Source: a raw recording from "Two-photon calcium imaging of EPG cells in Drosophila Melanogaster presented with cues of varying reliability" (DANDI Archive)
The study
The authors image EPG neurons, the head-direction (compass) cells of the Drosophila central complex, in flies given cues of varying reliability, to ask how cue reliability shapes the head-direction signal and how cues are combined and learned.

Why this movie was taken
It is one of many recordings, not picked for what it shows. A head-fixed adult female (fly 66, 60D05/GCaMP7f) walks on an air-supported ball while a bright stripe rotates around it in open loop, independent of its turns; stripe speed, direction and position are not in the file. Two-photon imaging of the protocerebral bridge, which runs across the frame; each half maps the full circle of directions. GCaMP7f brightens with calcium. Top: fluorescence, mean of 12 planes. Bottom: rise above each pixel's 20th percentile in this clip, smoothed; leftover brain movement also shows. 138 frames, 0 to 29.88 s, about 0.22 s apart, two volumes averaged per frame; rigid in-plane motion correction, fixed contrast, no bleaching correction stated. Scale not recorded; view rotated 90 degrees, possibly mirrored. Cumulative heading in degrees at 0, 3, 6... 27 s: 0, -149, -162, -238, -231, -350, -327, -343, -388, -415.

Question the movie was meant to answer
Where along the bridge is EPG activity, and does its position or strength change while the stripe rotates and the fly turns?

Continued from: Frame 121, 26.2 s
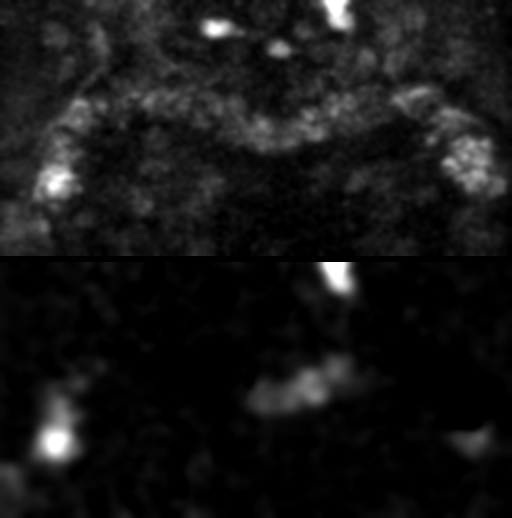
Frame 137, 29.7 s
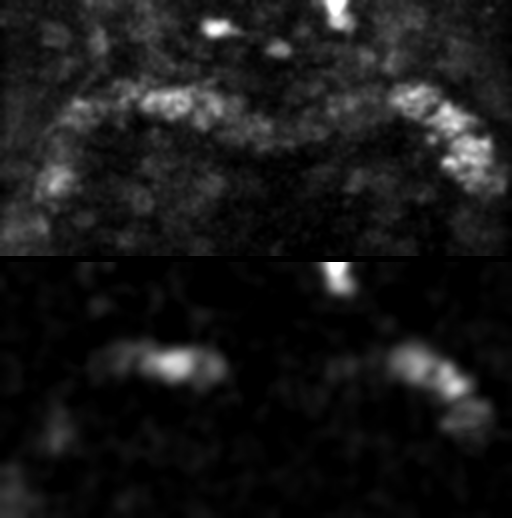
The compass hovers at its map's wrap point, makes another temporary crossing, then leaves it with a strong heading. By 27.3 s EPG calcium weakens and shifts slightly toward the near side, with the medial glomeruli of the first half and the opposite lateral end gaining. By 27.9 s both copies reach across the wrap as broad chains to mid-bridge glomeruli, then retreat by 29.0 s.

By 29.7 s both bumps are bright, centred near the middle of the first half and mid-laterally in the other. The midline is silent and the far lateral glomerulus nearly so, suggesting that excitation and inhibition have re-formed one heading. The preceding retreat favours continued rotation onto the near side, but the path is unresolved and a jump remains possible.

A soma stays bright while the far lateral glomerulus fades, so brain movement is a weaker explanation for that spot. No heading value follows 27 s, so neither the stripe nor turning can be assigned as the cause.

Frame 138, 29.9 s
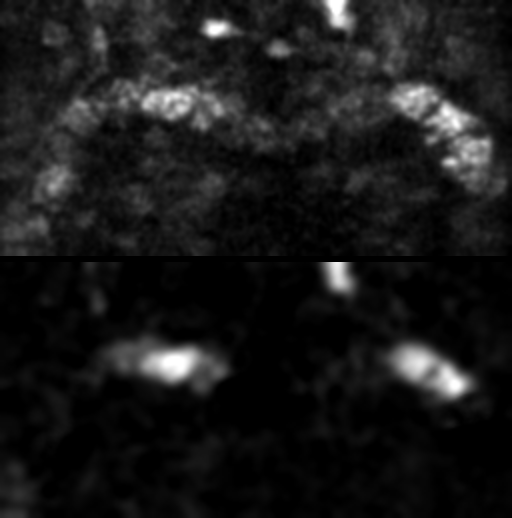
The compass finishes leaving its map's wrap point by sharpening its new heading, with the EPG peaks staying at nearly the same glomeruli while their flanks change. In the first half, calcium rises at the peak and its medial flank weakens as the lateral flank strengthens slightly. In the opposite half, the lateral flank falls nearly to its own low level, although those glomeruli still glow, and the medial part brightens. The far lateral glomerulus also loses its remaining rise.

The trailing edges lie where a bump leaving on the near side should leave them, which modestly supports the onward rotation suggested at 29.7 s over a jump. Recurrent excitation is probably strengthening the chosen site while inhibition trims its flanks, as in the earlier recoveries.

Across the clip, EPG position and strength change together in part: this site is usually occupied by a strong, compact bump, and approaches to the wrap are usually weaker, but the heading held at the wrap from 24.9 to 26.8 s was about as strong for its glomeruli. Strong states have come about every 2 s for most of the clip, and this one follows the 27.9 s activation by the same interval. That regularity points to the rotating stripe as the main pull, although the fly's own turning may follow the stripe too.

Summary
EPG neurons are compass cells. Each bridge half maps all directions, so one heading appears as two paired bumps. In other work, recurrent excitation and inhibition maintain the bump, PEN neurons shift it during turns (PMC5440168), and inhibitory visual ring neurons anchor it (PMC12724720). Here both copies rose and moved together throughout.

The compass repeatedly built a strong heading at similar glomeruli (4.6, 6.5, 8.5, 10.3, 12.0, 16.1, 19.8, 29.9 s), usually with the midline quiet. Between these it drifted, usually dimming, toward the map's wrap point, where the bridge ends and midline were active (3.1, 8.1, 11.6, 15.0, 21.8 s). The swings kept a rhythm of about 1.95 s. Some recoveries backed out through neighbouring glomeruli (6.3, 8.5, 12.0 s); others were too broad or fast to trace (10.0, 15.9 s). Activity briefly moved beyond the wrap at 14.4, 24.2 and 27.9 s, and from 18.8 to 19.6 s two headings seemed to compete. From 24.9 to 26.8 s the compass stayed at the wrap and missed a beat.

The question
EPG activity lies in paired bridge bumps, and both position and strength change. The 6.3 and 29.9 s frames show compact bumps at almost the same sites; 14.2 s shows broad activity at and beyond the wrap, and 17.9 s shows new sites lighting while old ones persist.

Strength is lower as the bump approaches the wrap, but not consistently at it: scaled to each glomerulus's own range, the heading held at 24.9–26.8 s is about as strong as the earlier ones. Glomeruli active most of the time also have a high baseline, which understates their rise.

The stripe is the likeliest main driver. Its position is not recorded, but the five rotating-stripe recordings compared here, from three flies, show a bump rhythm near either 1.95 or 3.9 s, as expected for two stripe speeds (about 185 or 92 degrees per second if one cycle is one lap). In another recording of this fly, the bump moves while heading stays constant for several seconds. Turning is not excluded: heading, sampled once a second, hints at the same 1.95 s rhythm, so the fly may turn with the stripe. Single turns were usually too small for the bump's swings.

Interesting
1. The bump follows the stripe's apparent rhythm without clearly circling the ring on each pass. It mostly rocks over about half the map, as if the stripe's pull competes with self-motion or the compass's own tendency to hold a heading. The rhythm is clear; its link to the stripe is strong but indirect. Test by aligning bump phase with recorded stripe position, then in darkness.

2. Some shifts of about three glomeruli (roughly 135 degrees) take about 0.2 s (14.2, 15.9 s). That is faster than the recorded turning, and faster than a stripe moving 185 degrees per second, so the bump may jump to a newly recruited site. The two sites at 18.8–19.6 s fit this. Moderate confidence in the shift; low confidence in the mechanism. Test with faster imaging and full ball traces.

3. The two copies look unequal, with one dim near the midline and one far lateral glomerulus very bright, but scaled to their own ranges they match closely. Uneven labelling or depth is the likely cause, not a left–right difference in coding or brain movement. Fairly confident. Test with a calcium-insensitive second fluorophore and more flies.

